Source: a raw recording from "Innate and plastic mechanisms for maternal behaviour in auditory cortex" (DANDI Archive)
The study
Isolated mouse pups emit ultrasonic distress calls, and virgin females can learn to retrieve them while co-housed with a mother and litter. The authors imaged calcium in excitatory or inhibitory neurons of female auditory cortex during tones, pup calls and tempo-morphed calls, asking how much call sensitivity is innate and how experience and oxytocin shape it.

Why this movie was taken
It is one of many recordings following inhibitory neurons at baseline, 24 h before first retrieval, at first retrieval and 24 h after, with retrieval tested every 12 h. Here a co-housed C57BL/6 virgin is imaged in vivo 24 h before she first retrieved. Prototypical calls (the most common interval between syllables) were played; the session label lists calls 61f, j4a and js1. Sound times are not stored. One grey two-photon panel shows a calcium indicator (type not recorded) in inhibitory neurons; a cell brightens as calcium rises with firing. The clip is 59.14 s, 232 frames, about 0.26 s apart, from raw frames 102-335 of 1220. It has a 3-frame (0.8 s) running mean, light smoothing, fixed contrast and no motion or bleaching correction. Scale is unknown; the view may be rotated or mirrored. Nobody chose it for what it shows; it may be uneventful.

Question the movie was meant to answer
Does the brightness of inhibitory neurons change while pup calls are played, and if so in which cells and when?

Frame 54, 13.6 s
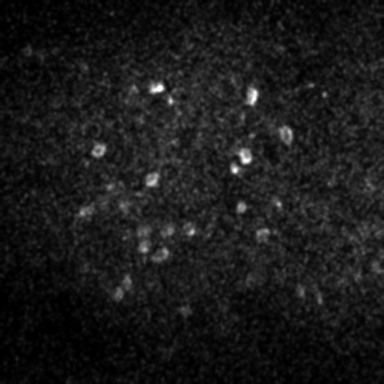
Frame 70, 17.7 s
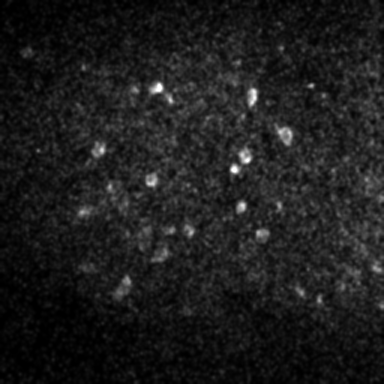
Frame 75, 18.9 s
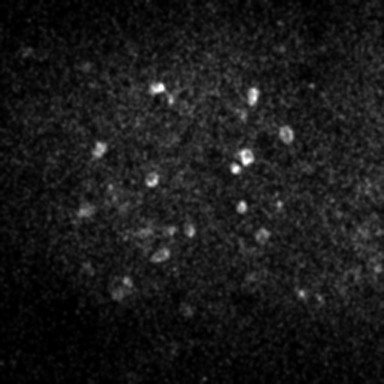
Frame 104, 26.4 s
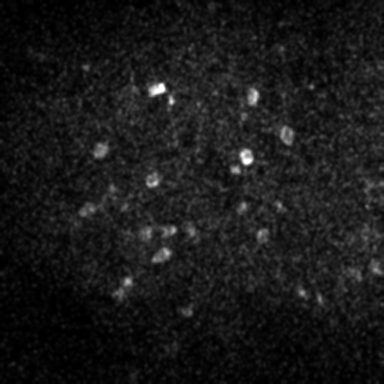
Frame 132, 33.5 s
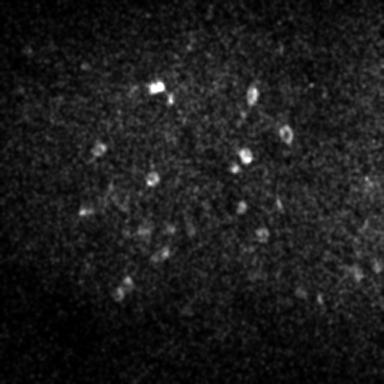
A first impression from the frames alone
Two separated interneurons share repeated calcium rises while the ring-shaped cell touching one of them keeps its own schedule. Seen: the two are high together near 13.5 s, 17-20 s and 41-43.8 s, and low together by 21.8 s and after 45 s. The ring-shaped cell joins only some of these bouts. From the notes: their correlation (0.74) barely drops after removing what they share with other somata and the neuropil (0.73). Inference: common input or electrical coupling, in a pattern that does not follow proximity. Against a fixed link, the small soma did not rise with the companion at 27.6 s.

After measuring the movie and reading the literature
Same small inhibitory cells brighten together across sessions
In one mouse's auditory cortex, two small inhibitory-cell profiles that do not touch often brighten together, though not always, while a larger cell next to one of them mostly does not, and the same two are also linked in a separate recording made before the mouse had met pups; why is untested.

Tests that would settle the cause could not be run: sound times, subtype labels and a z-stack are absent. My search for sound-locked periodicity missed its own positive control. What follows is therefore a description of shared activity, with its cause inferred.

The first reader saw two separated small inhibitory cells, a companion beside a ring-shaped cell (A) and a soma below it (B), brighten together while the ring cell (R) kept its own schedule. The pixels bear this out. After registration and neuropil subtraction, A and B correlate at 0.74 with zero lag, and neither correlates with R. Removing neuropil, motion and five components of the other cells leaves 0.72, in line with the notes. After detrending, the pair ranks first of 276 and exceeds both maximum-pair thresholds. The link is loose. B is active in 4 of 7 A bouts; A is active in all 5 B bouts, though B leads one by over a second. Outside the three main bouts r is only 0.38.

The most useful test was the same mouse's pup-naive baseline, which shows the same field. There A-B is 0.81, again first of 276 after detrending; B is active in 8 of 9 A bouts and A in 7 of 8 B bouts. A third small cell, c3, joins at 0.77 with both, but in the main movie at 0.52 with A and a borderline 0.38 with B. At baseline four further cells correlate with A at 0.50-0.61, so the data do not define a closed group. R is active in 3 of 9 baseline A bouts, so its 'own schedule' is relative. The whole pattern of pair correlations is only partly kept (r = 0.40), and 5 of the 10 strongest pairs do not stay in the top tenth.

Artefacts are poor explanations: A and B hardly saturate, motion explains at most 14% of variance, profile shapes hold, and dropping to non-overlapping frames barely changes r. Only part of the raw recording was available.

Selective shared input to similar interneurons is the best reading; shared sound tuning is a serious rival and part of the same family. Electrical coupling is neither supported nor testable here.

Stronger correlation within interneuron subtypes is known in visual cortex (PMC9279161). The source paper could not be read. What is left as new is modest: one pair, one mouse, two one-minute clips, linked before and during co-housing. Aligning all four stages with sound times and labelling the cells would decide it.

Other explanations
1. Shared sound drive: both cells tuned to the same playback (about 30% as sole cause; overlaps the best explanation). For: calls played in both sessions, bouts last seconds, more cells join at baseline. Against: irregular bouts, unequal sizes. Untested: sound times missing, and my folding test missed its own positive control (z -0.06 and 0.36).
2. Electrical coupling as main cause (about 5%). Against: 39 px apart, separate rises, a third cell 56-75 px away. The scale is unknown and a 0.8 s running mean hides the timing.
3. Depth motion bringing two caps into plane together (about 5%). For: small profiles; no z-stack. Against: motion explains at most 14% of variance, profile shapes hold, neighbour R not dragged along in the main movie, repeats in a second session.
4. One neuron seen twice, soma and dendrite (about 3%). Against: each rises without the other.
5. Neuropil or light spill (about 2%). Against: seed map confined to few cells, residual correlation with neuropil near zero.

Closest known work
Nearest opened: PMC9279161 (passages read), Bugeon et al. 2022. Same - two-photon imaging of inhibitory neurons in mouse cortex; spontaneous correlations within a subclass, type or subtype are stronger than across them. Different - visual cortex, groups of identified cells; the passages read do not follow a given pair across sessions or maternal experience. Left as new: one unlabelled auditory-cortex pair linked in a pup-naive and a co-housed session.
PMC9683790 (passages read): VIP cells recruited synchronously by reward and punishment; task-locked, so different.
PMC4987578 (opening seen in search, a check, not opened): electrical coupling promotes synchronous firing of layer 1 interneurons.
PMC4882376 (opening only, a check, not opened): coupled cerebellar Golgi cells correlate in vivo; millisecond scale.
Leads recalled but not available: PMC4961215 and PMC6390950.

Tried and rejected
No duplicated frames. Depth/lateral motion, saturation and neuropil rejected as main causes. Could processing have made it? The 3-frame running mean smooths both traces but does not tie two cells together: using every third frame leaves r 0.62-0.72 (main) and 0.80-0.83 (baseline), and changes over 3 frames still correlate at 0.54 and 0.74. Fixed contrast: A and B hardly saturate. Single-plane imaging: no projection, but axial motion is only indirectly excluded. Excerpting: 234 of 1220 raw frames; the rest was not seen, so the long-run correlation could be lower. Folding at 12-60 frames: void, positive control missed. Automatic cell finding missed A beside R, so A-B rests on hand-placed regions. top-c1 (0.75/0.74) falls to 0.24/0.68 after detrending; top is 17-19% saturated.

